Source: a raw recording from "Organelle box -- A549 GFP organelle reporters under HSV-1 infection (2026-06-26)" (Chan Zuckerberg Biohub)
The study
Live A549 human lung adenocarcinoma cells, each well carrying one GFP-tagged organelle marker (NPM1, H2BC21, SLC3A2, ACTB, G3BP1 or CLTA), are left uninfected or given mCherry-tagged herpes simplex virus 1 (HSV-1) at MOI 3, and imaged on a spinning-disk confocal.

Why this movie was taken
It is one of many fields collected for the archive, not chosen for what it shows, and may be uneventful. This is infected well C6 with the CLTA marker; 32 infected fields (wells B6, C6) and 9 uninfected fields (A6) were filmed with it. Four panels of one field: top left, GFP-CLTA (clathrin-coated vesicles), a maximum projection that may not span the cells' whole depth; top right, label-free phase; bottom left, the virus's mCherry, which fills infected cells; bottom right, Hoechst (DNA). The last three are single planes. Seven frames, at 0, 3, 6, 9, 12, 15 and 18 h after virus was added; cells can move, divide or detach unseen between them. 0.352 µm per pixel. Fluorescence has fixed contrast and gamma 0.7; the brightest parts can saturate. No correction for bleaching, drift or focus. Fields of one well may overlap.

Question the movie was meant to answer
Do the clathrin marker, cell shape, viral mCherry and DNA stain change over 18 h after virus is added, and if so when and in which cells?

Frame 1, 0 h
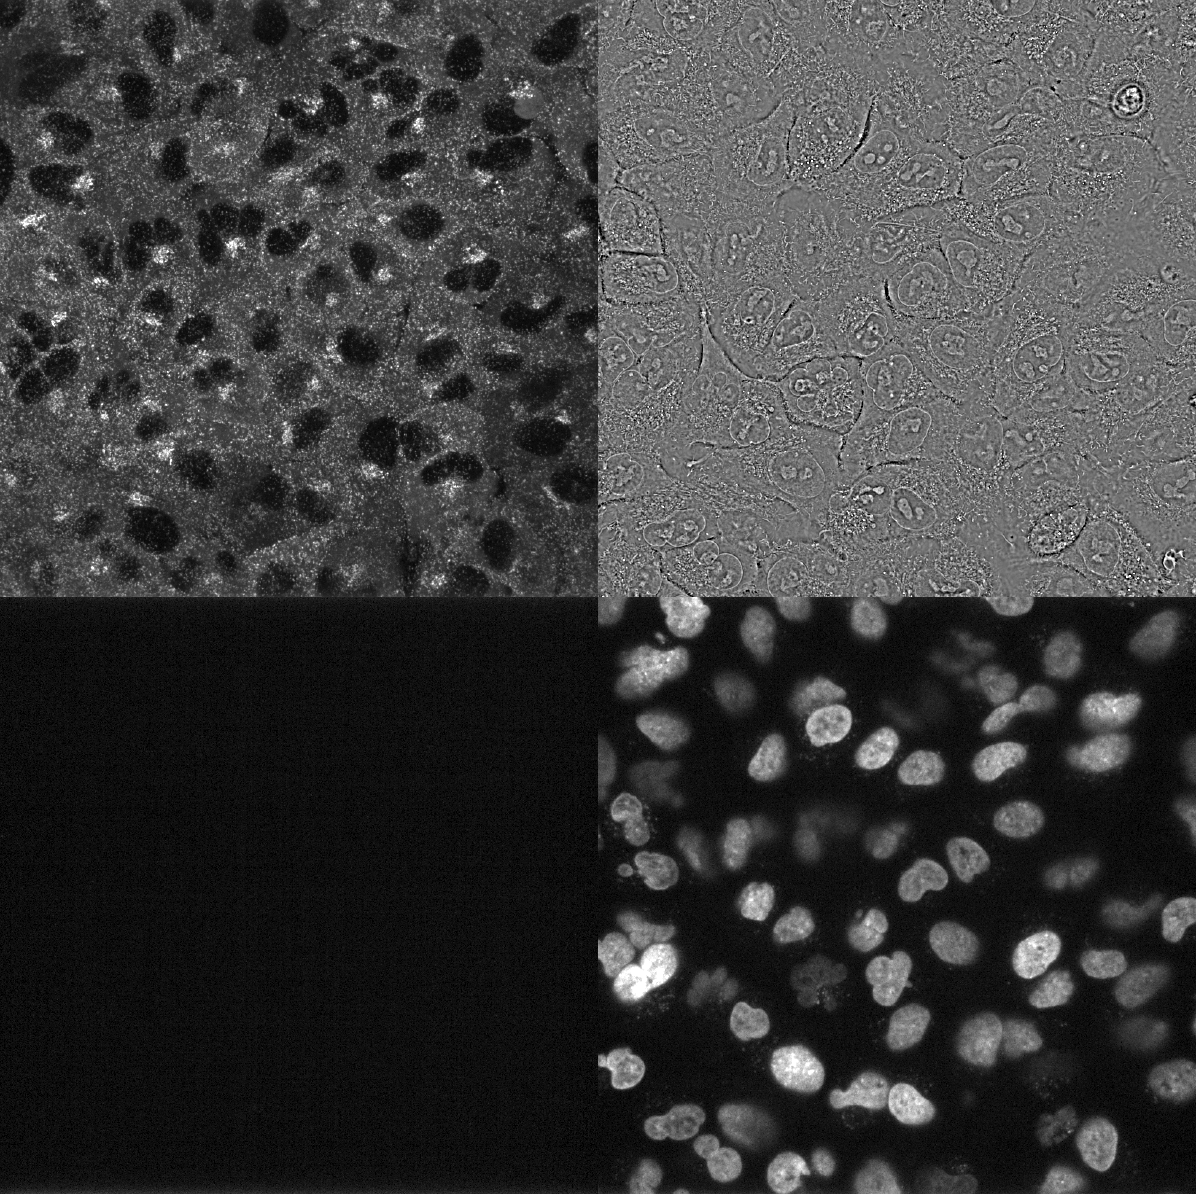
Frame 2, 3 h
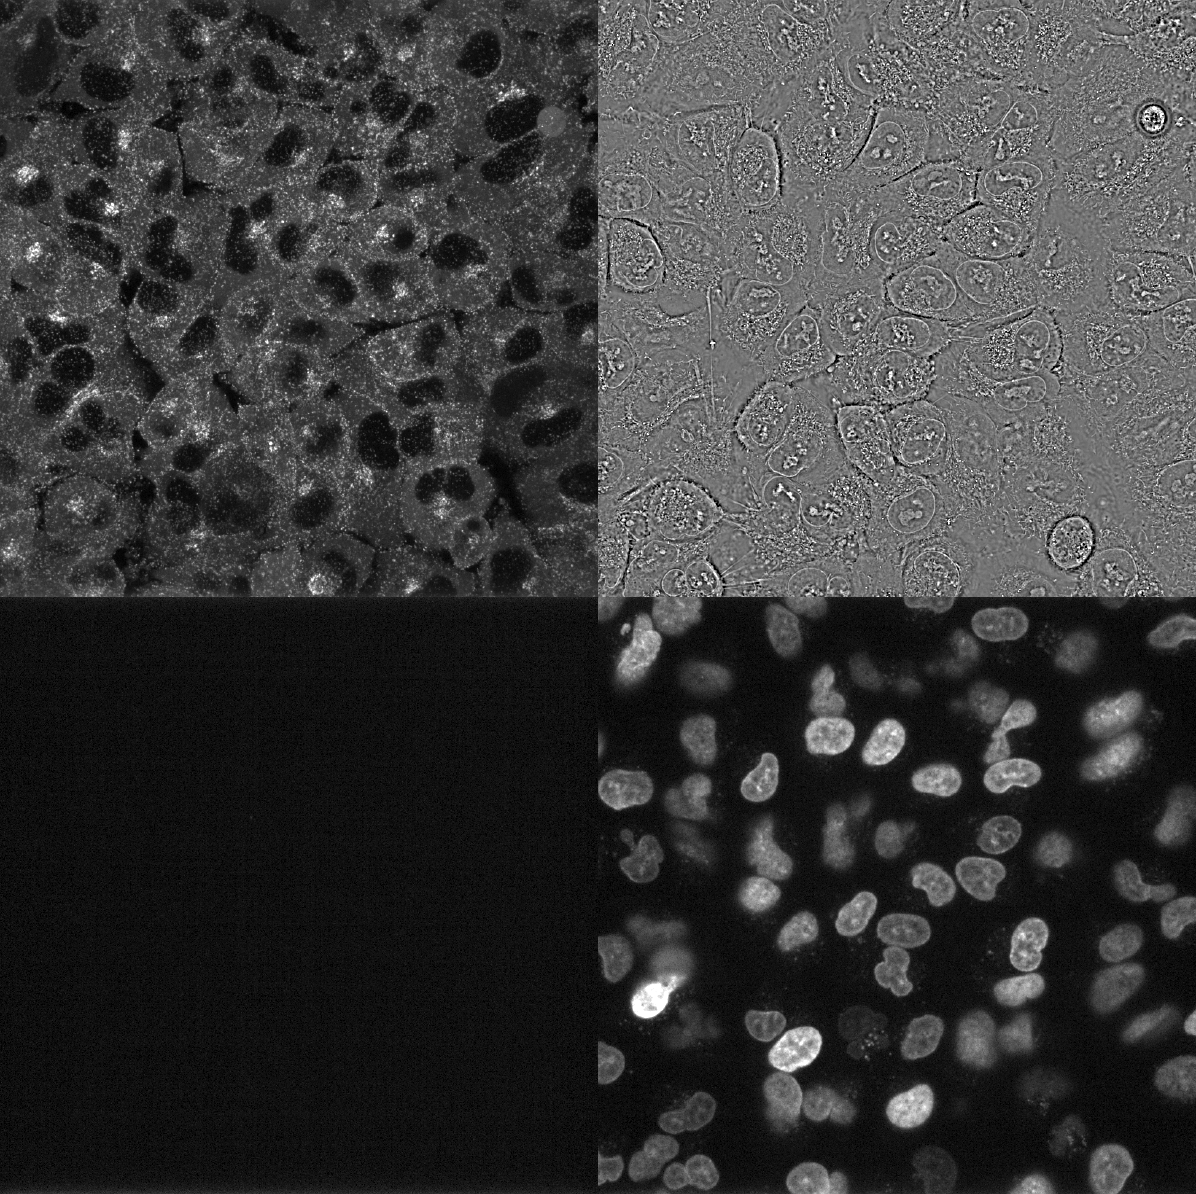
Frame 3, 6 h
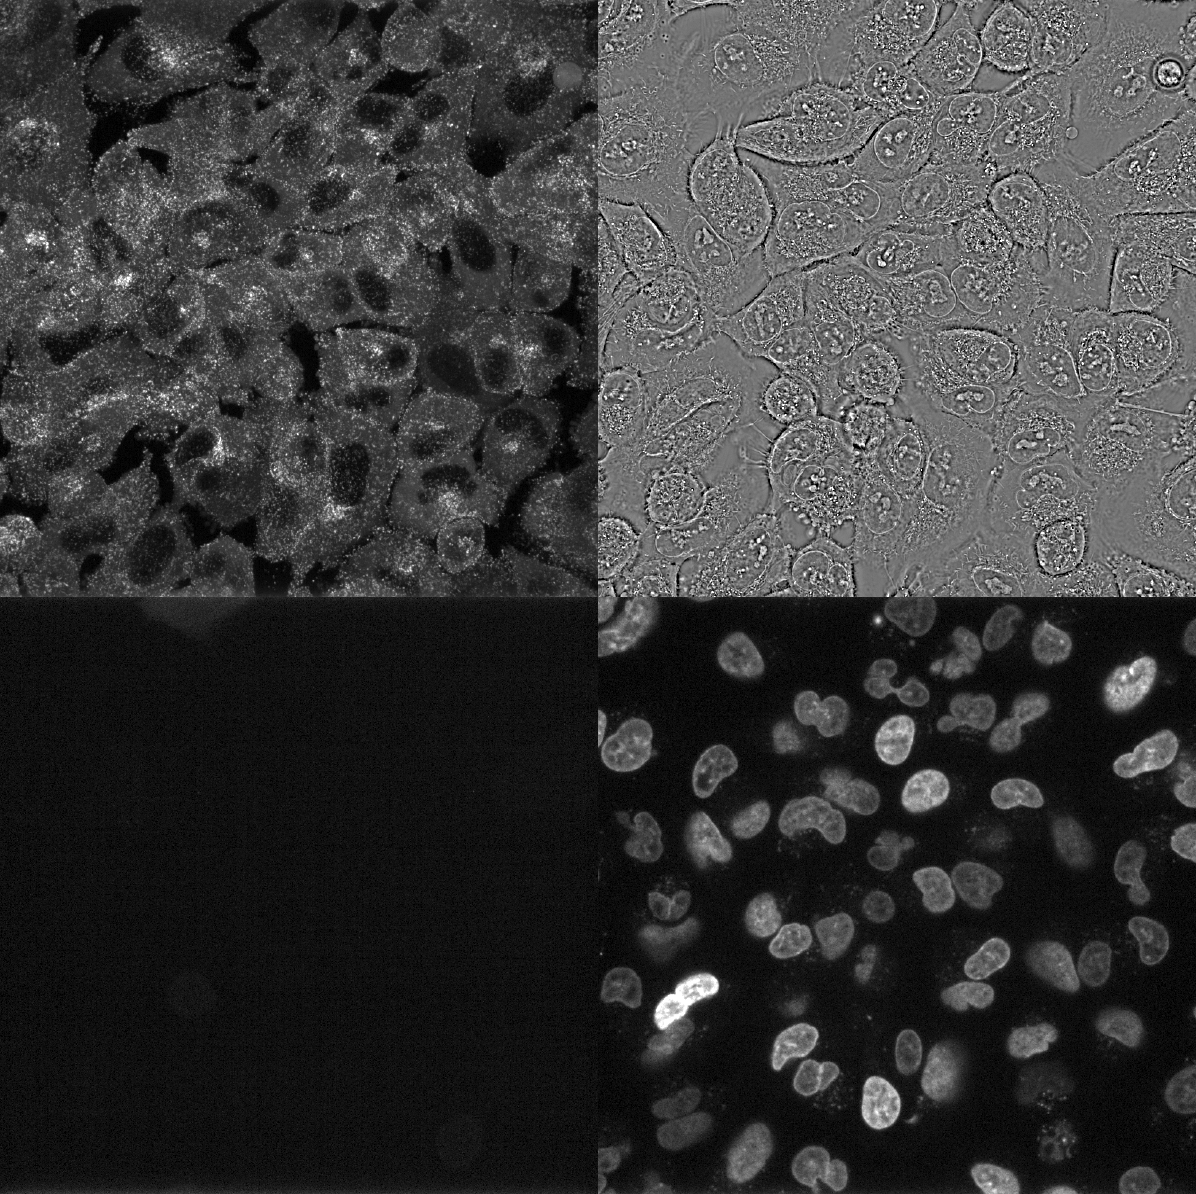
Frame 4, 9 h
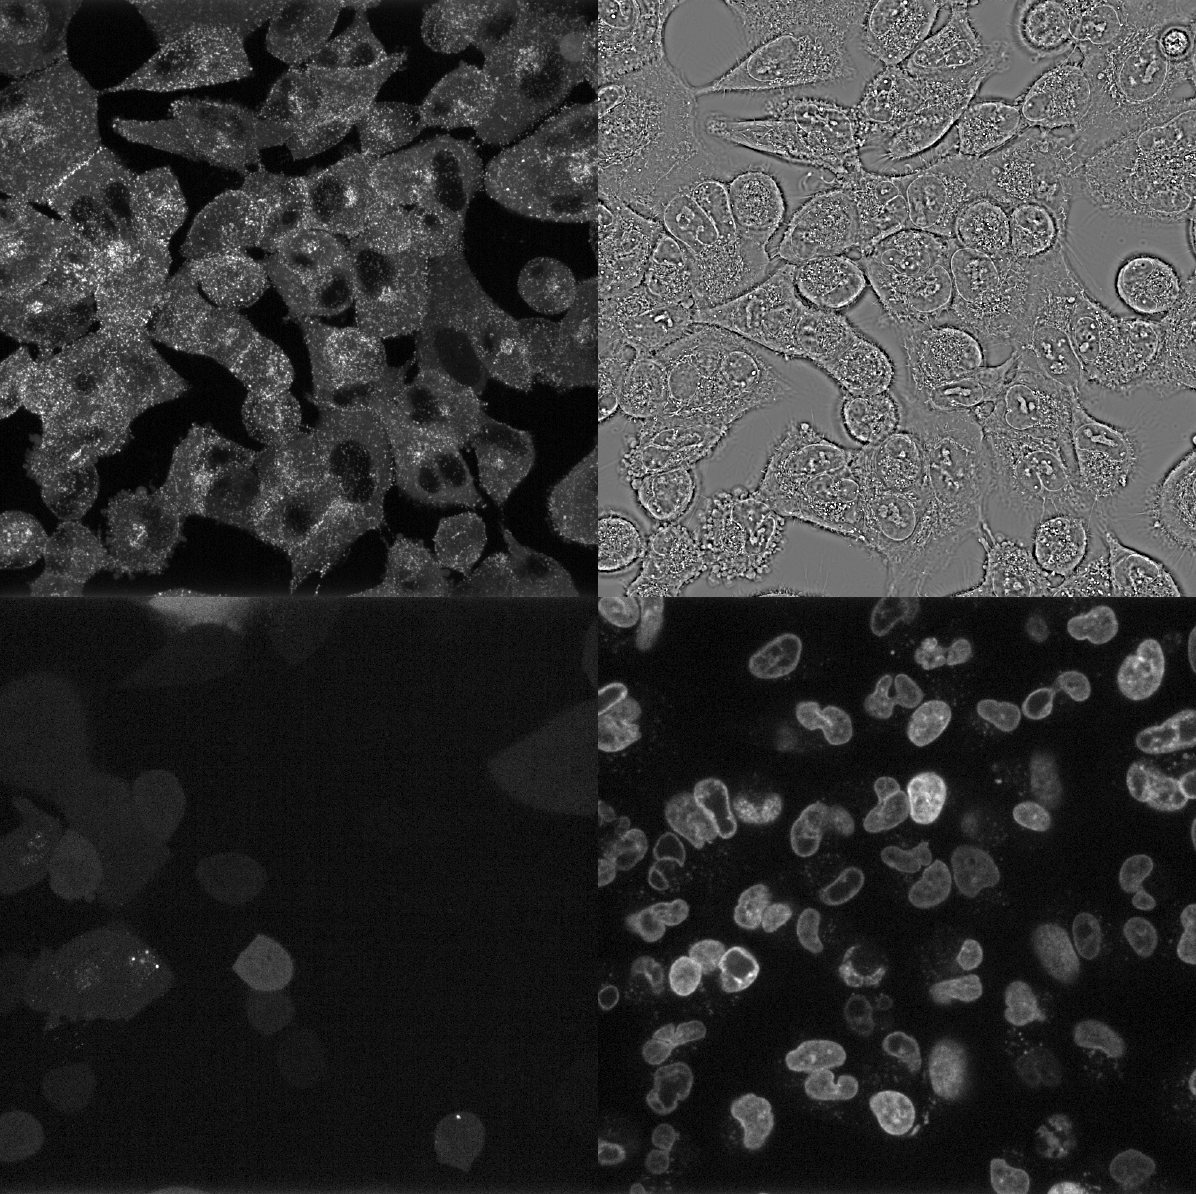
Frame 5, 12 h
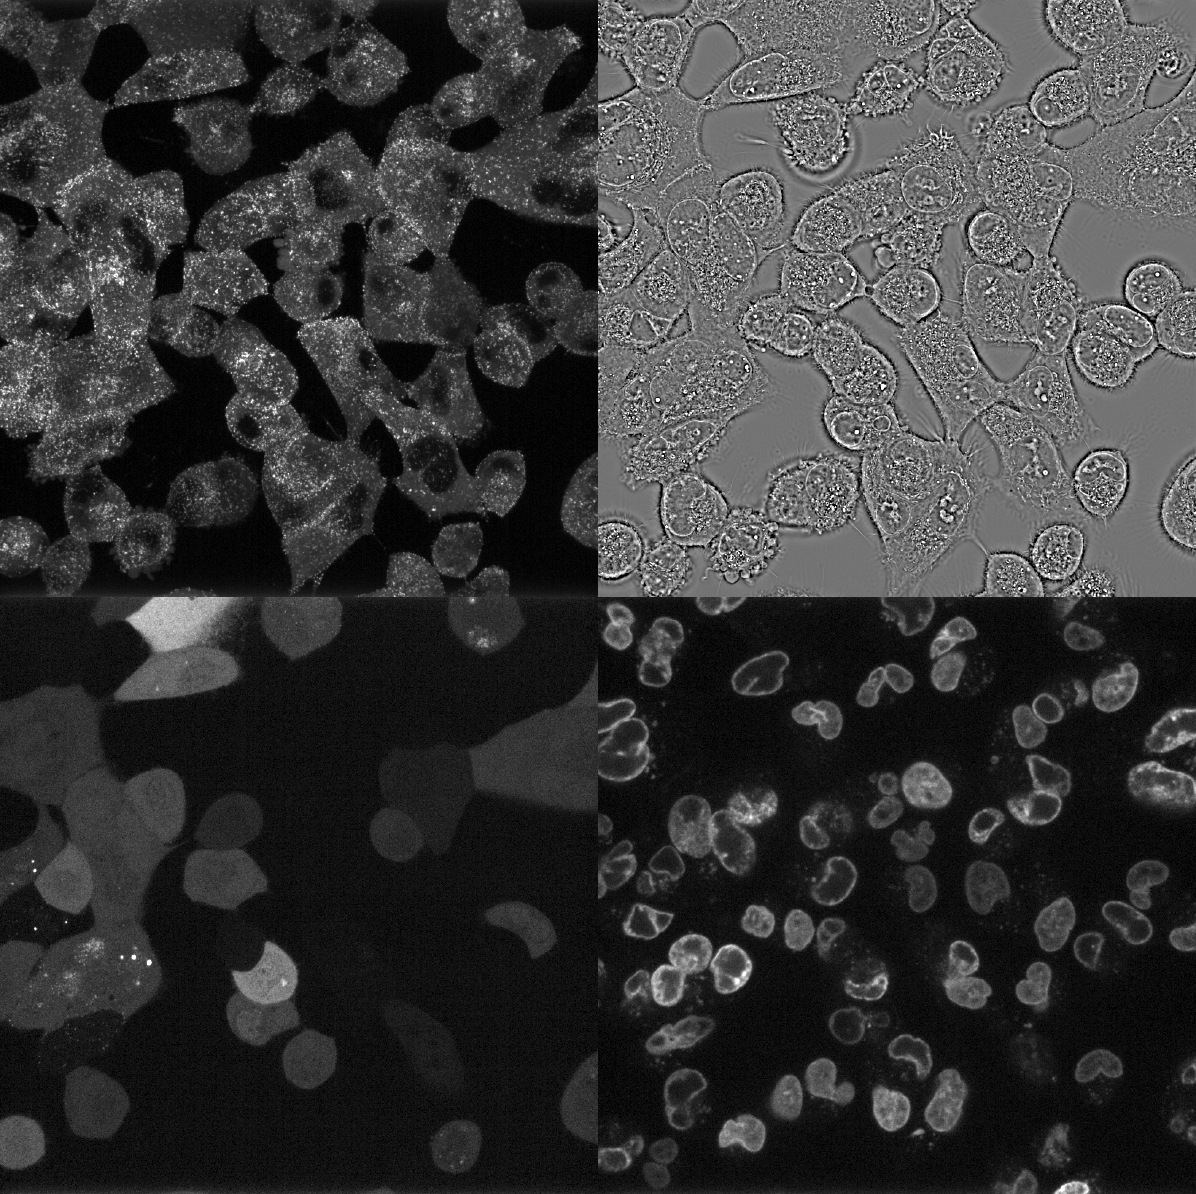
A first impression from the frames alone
Sheet loosening and DNA margination precede detectable reporter. Frames: gaps of about 1% open at 3 h, and rim-to-core Hoechst rises from about 0.7 to 0.9. At 6 h about a quarter of measured mCherry-negative nuclei have more DNA at the rim than the core, a pattern not found in uninfected nuclei. Only a few cells are positive then. Inference: early viral proteins, tegument or entry signalling may act on adhesion and chromatin before reporter accumulates, or reporter maturation and detection limits hide expression. Controls were one sparser well, so density or handling could contribute to the loosening.

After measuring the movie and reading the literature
DNA shifts slightly before virus reporter is seen
In herpes-infected lung cells, DNA moves slightly toward the nuclear edge by about 6 hours, when only about 2-4% of measured nuclei show the virus's red reporter, most likely because the reporter lights up late; the same claim for 3 hours did not hold once image sharpness was matched.

What does not hold comes first. The 3 h chromatin shift disappears on pooled focus matching (0.95 vs 0.94). Uninfected nuclei do show the rim pattern: 14% of focus-matched ones exceed 1.2, and a binucleate pair reached 2.2. The tests of cause (density-matched mock, inactivated virus, polymerase inhibitor, viral-protein stain) cannot be run on these movies.

What holds is narrower. HSV-1 replicates in the nucleus, and its replication compartments push host DNA outward. At 6 h in the main movie, 27 of 49 mCherry-negative nuclei have more DNA at the rim than the core, against 14% of uninfected nuclei, but nuclei also became sharper over those frames. After matching, 63 infected mCherry-negative nuclei remain higher than uninfected ones (1.08 vs 0.94). The effect is robust in both fields of well C6 against early and late-confluent controls in most windows, and weak in the B6 field, where it appears in only one of three. Tracked nuclei rise about 9% from 3 to 6 h after halo adjustment (n=71).

The sheet loosens too. Only cracks are visible at 3 h, with threshold-dependent area. Gaps reach 4.4% by GFP and 1.4% by phase at 6 h, and 18% and 9% at 9 h; B6 opens only at 9 h. The GFP projection may miss thin edges and enlarge gaps, but phase follows the same course. Uninfected fields began sparse and closed, so they are poor density controls.

Does the early rim foretell the reporter? Of 74 tracked negative nuclei, nine were positive by 9 h; six of the nine already exceeded 1.2, versus 14 of 65 others. That is suggestive, not firm: AUC 0.69, p=0.07, and the correlation is almost as strong among non-converters, which points to sub-threshold signal or an optical confound. Three of the nine were mCherry-positive at 9 h without a hollow nucleus, so the order is not fixed cell by cell. The 3-to-6 h and 9-to-12 h links were null.

The simplest reading is that many of these cells are already infected and the reporter lags. Hoechst margination between 4 and 8 h, concurrent with replication-compartment growth, is published (PMC6832731), and stages vary widely at this dose. Entry-driven nuclear effects exist, so an earlier mechanism is possible, but nothing here requires one. The record does not name the reporter's promoter, so 'before mCherry' cannot be read as 'before viral expression'.

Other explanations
1) Focus/shape artefact: Hoechst is a single plane, focus drifts, and rounding nuclei are cut more sharply. It accounts for the 3 h rise and part of the 6 h rise. As the whole 6 h effect: about 20%, higher for B_6_8 alone. Against: survives all three windows in main versus confluent controls; by 9 h nuclei are plainly hollow.
2) Density or handling: infected wells started confluent, the control well at 23-30% gap, so control gaps could only close. Cause of 3 h cracks about 35%; of 6-9 h gaps about 10%. Against: control fields confluent by 15-18 h do not come apart (0.1-1.3% gap) and have lower matched rim/core than C6 at 6 h.
3) Immediate-early, tegument or entry signalling before viral DNA replication (the reader's inference): compatible, untested; about 10%.
4) Stress or paracrine response in truly uninfected neighbours: about 5%; most nuclei are positive by 18 h, although lost cells could bias that.

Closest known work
NEAREST: PMC6832731 (opened, passages): Hoechst chromatin relocates to the periphery as ICP4-marked replication compartments enlarge; central and peripheral at 4 h, peripheral at 8, 12, 16 h; later in B cells than Vero. Same phenomenon and window. Left as new: only that in A549 with this reporter a small rim shift is measurable while most cells are reporter-negative; that is a property of reporter timing as much as of the virus.
PMC8673650 (opened, passages): chromatin layer densest around 8 h, loosening later; no reporter-negative analysis.
PMC7948757 (opened, passages): eYFP-ICP0/gC-mCherry stages, wide spread at MOI 3, rounding in late stages with shape change seemingly starting in stage 2; no Hoechst margination test in the passages read.
PMC6249643 (opened, passages): HSV-1 cytopathic effect from 8-10 h in HeLa, later than 6 h gaps here.
PMC13506004 (opened, passages): entry-dependent nuclear DNA blebbing at 1-3 h without viral gene expression; blebbing, not a rim shift.
PMC5671993 (abstract only): gene-expression onset varies by more than 3 h between cells.
PMC3795045 (abstract only): histone mobilisation without HSV-1 protein expression.
PMC5378911, PMC5473834 (abstracts only): margination late in infection.

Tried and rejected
Raw comparison with uninfected nuclei: unfair because controls are blurrier; replaced by halo matching in three windows. Fixed-depth and brightest-shell rims agree in direction. Nuclear brightness as a confound: inconsistent in infected fields (rho 0.16, -0.27, -0.04) and 0.25 in controls, so not a single explanation but not fully removed. Sub-threshold mCherry: no mean excess in negatives at 6 h (1.99 vs control 2.19), yet rim/core correlates weakly with it (rho 0.21, p=0.02). Gap area by one GFP threshold: unreliable at 3 h, so phase was added. GFP is a projection that may miss thin or low cell edges, which can exaggerate gaps; phase gives about a third to half of the GFP area, same trend. Tracking kept 74 unambiguous negative 6-9 h links, a minority of nuclei; main links and the 9 converters were inspected, other links not. Gamma was inverted; black-point clipping and 255 saturation were not modelled. Searches on replication-dependence, on pre-reporter nuclear DNA pattern, and on adhesion loss found no direct precedent.

